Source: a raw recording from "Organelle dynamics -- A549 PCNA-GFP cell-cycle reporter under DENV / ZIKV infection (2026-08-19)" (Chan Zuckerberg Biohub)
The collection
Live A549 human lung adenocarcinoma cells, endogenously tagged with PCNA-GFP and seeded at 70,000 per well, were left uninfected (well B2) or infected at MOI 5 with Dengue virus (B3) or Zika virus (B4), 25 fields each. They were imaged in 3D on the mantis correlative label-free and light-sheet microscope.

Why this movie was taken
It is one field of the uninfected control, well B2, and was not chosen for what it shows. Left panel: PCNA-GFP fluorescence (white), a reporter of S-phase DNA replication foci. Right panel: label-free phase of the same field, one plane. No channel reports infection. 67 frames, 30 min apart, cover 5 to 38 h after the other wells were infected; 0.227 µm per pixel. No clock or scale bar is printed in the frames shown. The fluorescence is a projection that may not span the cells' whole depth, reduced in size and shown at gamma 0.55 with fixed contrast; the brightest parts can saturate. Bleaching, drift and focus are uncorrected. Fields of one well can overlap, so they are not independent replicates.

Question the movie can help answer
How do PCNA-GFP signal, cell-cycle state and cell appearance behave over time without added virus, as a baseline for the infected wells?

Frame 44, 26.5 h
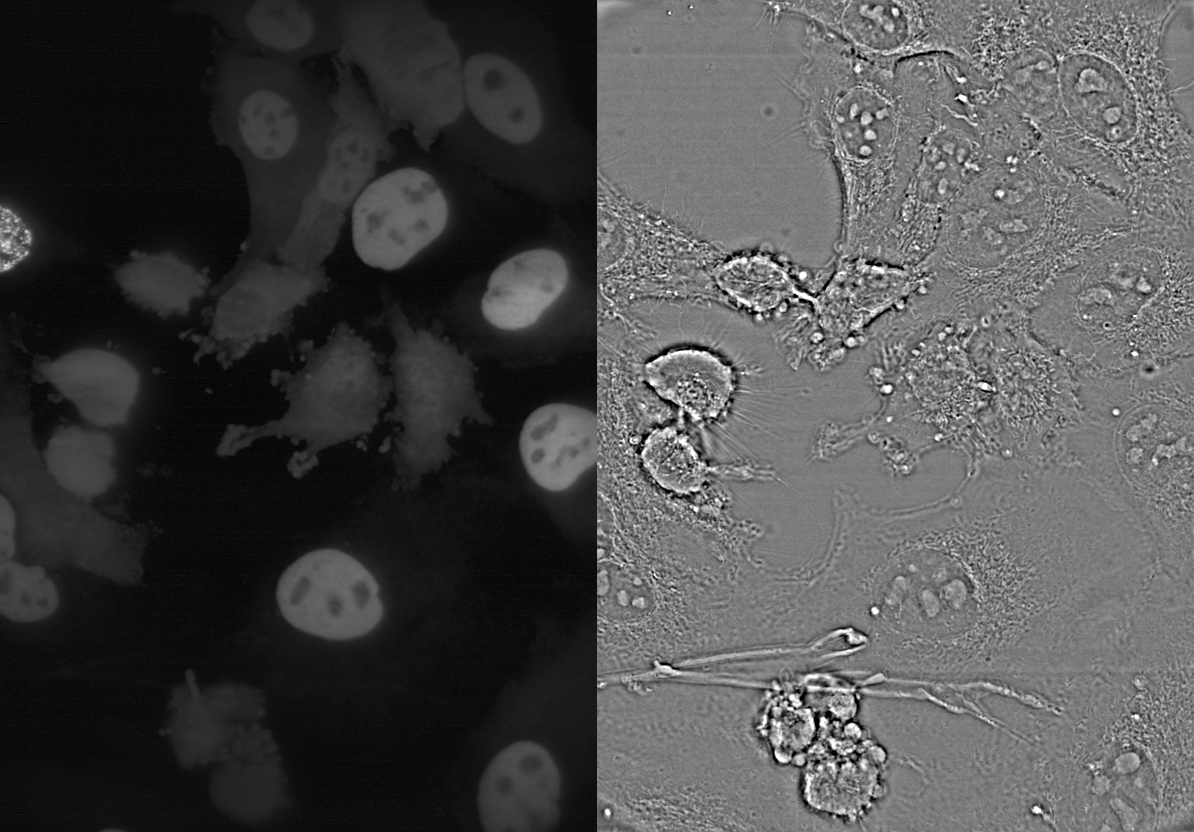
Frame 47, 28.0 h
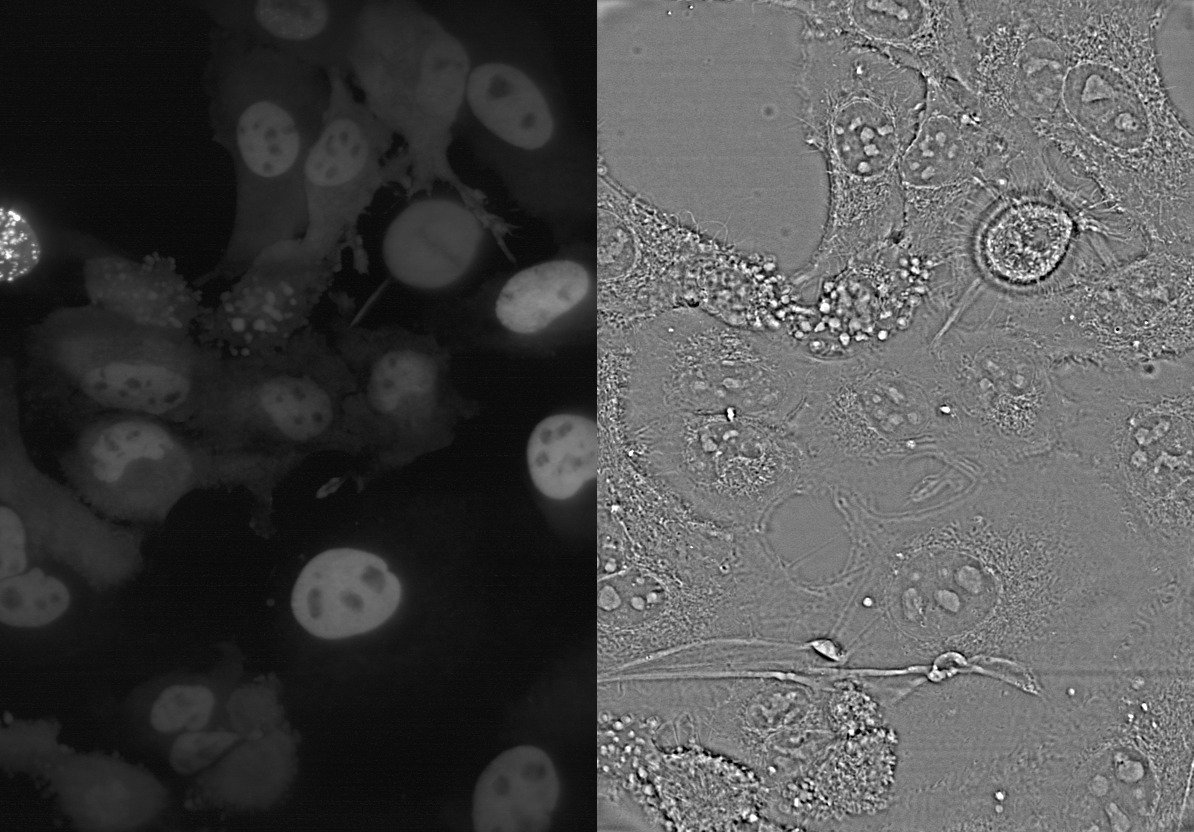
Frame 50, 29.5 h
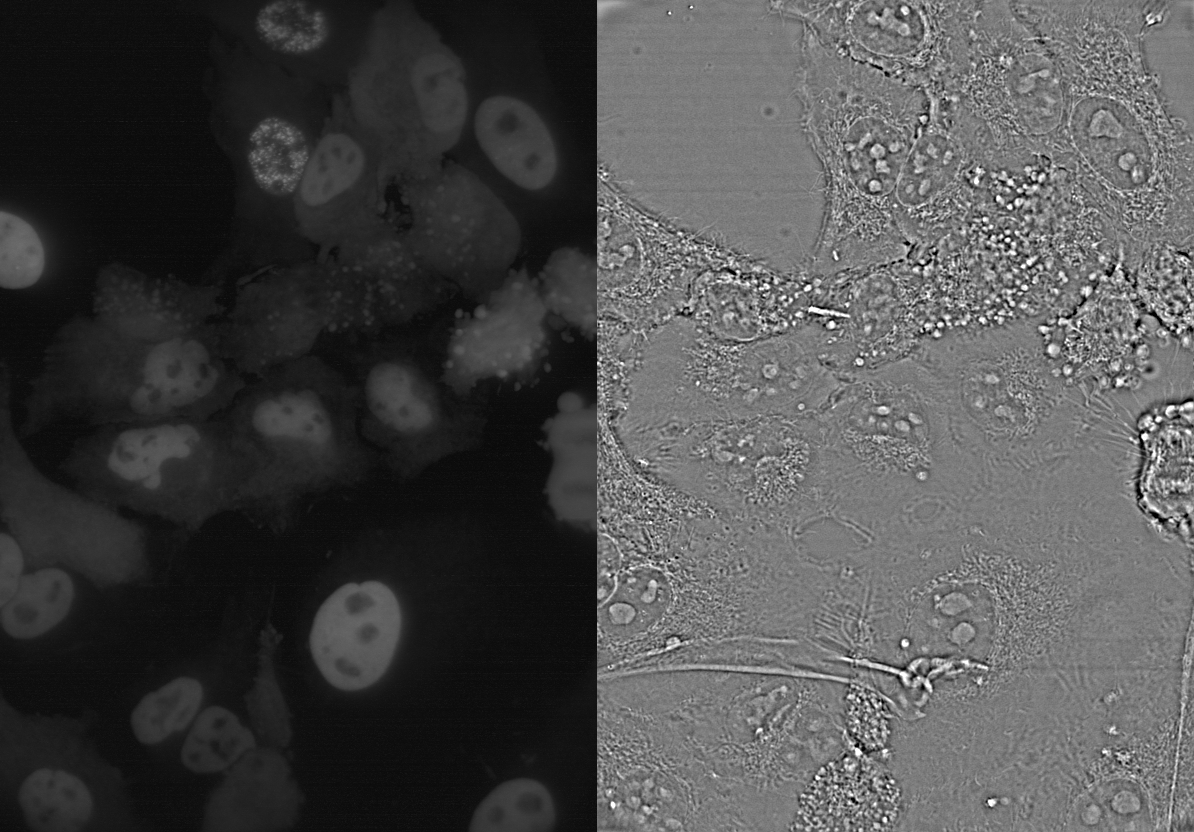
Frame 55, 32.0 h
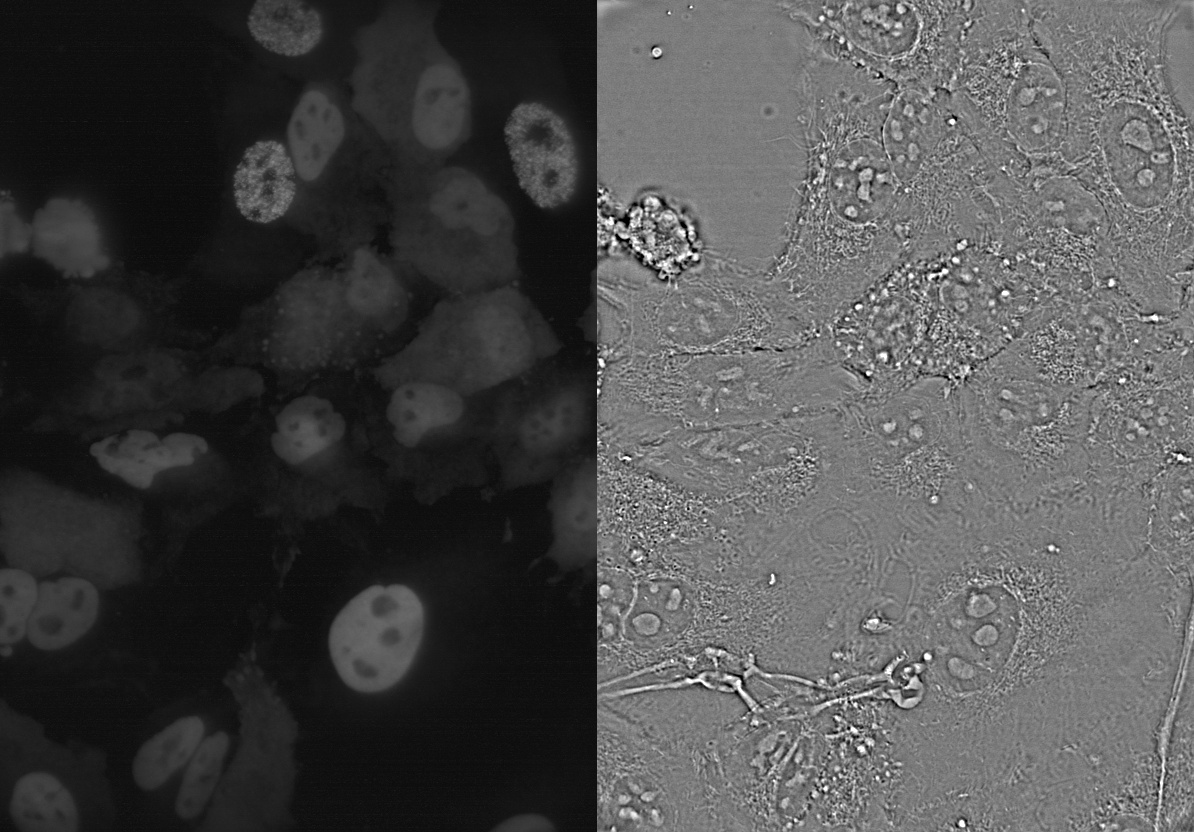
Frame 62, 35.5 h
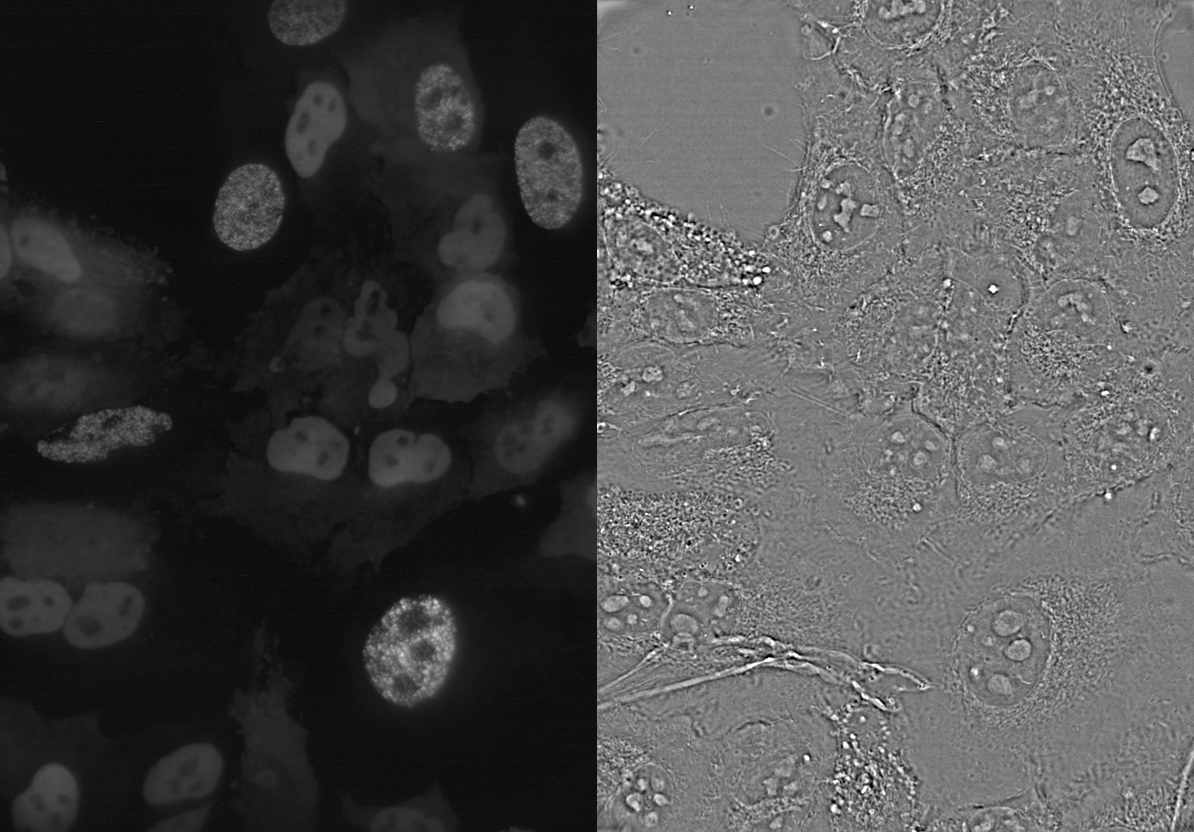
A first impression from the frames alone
Two apposed nuclei beside a PCNA-filled body without a nucleus, seen twice in one field. Seen: the slow lower mitosis held a plate-like bar at 25.5 and 26 h, became a perhaps three-lobed blebbing cluster, and left two closely placed nuclei beside a vesicle-rich body with uniform PCNA. That body holds only a PCNA ring, growing from about 4 to 6 µm after 34.5 h. At the left edge, from about 29.5 h, two apposed diffuse nuclei lie next to another granular body with uniform PCNA and no visible nucleus, largely in view by 38 h. Known: soluble PCNA concentrates in an intact nucleus, so uniform PCNA in a flat interphase body suggests no competent nucleus. Inference: both could come from a misplaced or regressed furrow that left a binucleate cell and a cytoplast, the lower one possibly with a micronucleus. The left-edge origin was not seen, so the shared mechanism is a guess.

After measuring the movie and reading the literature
One division left two nuclei together, one body nucleus-free
In an uninfected culture one lung cancer cell divided so that both visible nuclei ended up on one side, while the other side became a body with no visible full-sized nucleus that lasted the remaining 11 hours of the film; a second such body lay beside two touching nuclei at the field edge, but its origin was not filmed.

First, what could not be tested. There is no DNA or membrane label, no z-stack, and 30 min between frames. The fluorescence is a projection that may miss part of a cell's depth, so it could in principle hide a nucleus. Granular daughters in this field and in field 0078 did look nucleus-free for hours before a nucleus appeared. My uniformity ratios do not settle this, because their masks removed bright pixels.

A dividing cell normally sends one nucleus to each side. In 1 of 1 filmed event here it did not. A cell with one straight plate at 25.5-26 h became a blebbing three-lobed cluster, and by 27 h two nuclei lay in one lobe while the other two lobes held diffuse PCNA and no visible nucleus. Phase shows a border between them. The nucleus-free part was inside the frame at 27-28 h and reached the lower edge from 28.5 h. It lasted to the end of the movie, 11 h, with only a small ring inside.

The second arrangement is an outcome without a filmed cause. A flat body at the left edge is present from about 15 h, keeps its PCNA level from 16.5 to 38 h (median 34-46), and shows no nucleus or nucleoli beside two nuclei with sharp nucleoli. A line between these nuclei may be a cell border, so neither binucleation nor a shared origin is shown.

The best explanation for the lower event is aberrant cytokinesis that left a two-nucleus side and a cytoplast (about 0.75). The mechanism is inferred. A nuclear tip and a bead at the junction (measured only at frame 48) slightly favour a nucleus pushed back through the neck over a furrow placed off the midzone.

The ring is weak but visible from about 35 h, with peak/background up to about 2. Its diameter scatters between 3.5 and 4.9 µm, so growth to 6 µm is not confirmed. A micronucleus and a vesicle are about equally likely.

Against generality: 0 of 4 other control fields showed it, in roughly 20 divisions estimated by eye at every second frame, and the dengue field could not be scored. No rate can be given.

The kind of event is known. LIS1-deficient mouse fibroblasts gave one binucleate and one anucleate daughter, the other daughter dying (PMC7112955). What remains is one case without added virus in which the nucleus-free side persisted for hours. For this dataset, it shows only that such a body can occur in a well without added virus.

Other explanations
1. Hidden nucleus in another plane: about 0.15 for the lower body, 0.1 for the left. FOR: granular daughters elsewhere look nucleus-free in PCNA for hours and then show a nucleus (main upper-left body, frames about 44-53; field 0078 top, about frames 45-51); the projection may not span full depth; the lower body is so granular that its phase image cannot rule out a nucleus. AGAINST: the lower body's small ring is visible 6-11 h later with no larger nucleus; the left body is flat for 21.5 h beside sharp nucleoli; granular bodies of the main movie showed a nuclear outline in phase.
2. Three-pole division with one pole lacking chromatin: about 0.15. FOR: three lobes, and the two segmented nuclear areas differ (about 120 and 60 µm2, frames 46-48). AGAINST: one straight plate. The areas come from touching, tilted nuclei whose watershed labels jump by frame 52 (61 and 184 µm2), so they decide nothing.
3. Unrelated neighbouring cell: very unlikely for the lower event, where the lobes occupy the rounded cell's site one frame later; open for the left pair.
4. Ring is a vacuole, endosome or ruffle: about 0.5.
5. Dying fragment: not favoured, as both bodies stay attached and keep PCNA, but viability was not tested.
6. Imaging light stress as cause: not testable; every field was imaged.

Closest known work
Nearest, opened by search terms: PMC7112955. In LIS1-deficient mouse embryonic fibroblasts, cell shape and chromosomes oscillate during cytokinesis with huge polar blebs; in one example (Fig. 5B by its text and caption) one daughter is anucleate and the other inherits both chromosome sets and is binucleate. Same: both nuclei to one side, anucleate other side, strong blebbing. Differs: mutant mouse cells with DNA and tubulin labels; there the other daughter underwent cell death, here the body lasts 11 h in wild-type-genotype-for-this-purpose A549 reporter cells without added virus. What is left as new is only that single survival and an unidentified PCNA ring.
Opened, no relevant passage returned: PMC4910772 (nanotube-induced binucleation), PMC3382600 (confined multi-daughter division), PMC2289843 (multipolar mitoses).
Not opened, abstracts only: PMC12341899 and PMC7500557 (artificially enucleated cells remain able to migrate or be studied); PMC7502055 (micronuclei mostly persist in HeLa).

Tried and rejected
First ring track followed the lower nucleus; discarded and reseeded.
Profile centred on the blurred peak showed no dark core (core/rim about 1.0); recentring found one but is biased toward it.
Uniformity ratios are weakened by masks that removed bright pixels, and had no positive control; kept only as numbers.
Bead measurement is valid at frame 48 only.
Genome accounting by nuclear area failed: nuclei touch, labels jump, and of four reference seeds one hit background (no area) and one took in 917 µm2 of cell.
Overlap with other fields: phase correlations with the main field of 0.08-0.16 at offsets that disagree between frames, against 1.0 in the self-check; fluorescence correlations of 0.79-0.92 were at small overlaps with disagreeing offsets and are uninformative. No overlap shown, so the left pair could not be traced.
Tests the claim needs that cannot be run here, with no tool calls left: z-stacks, DNA, lamin and membrane labels, frames closer than 30 min.

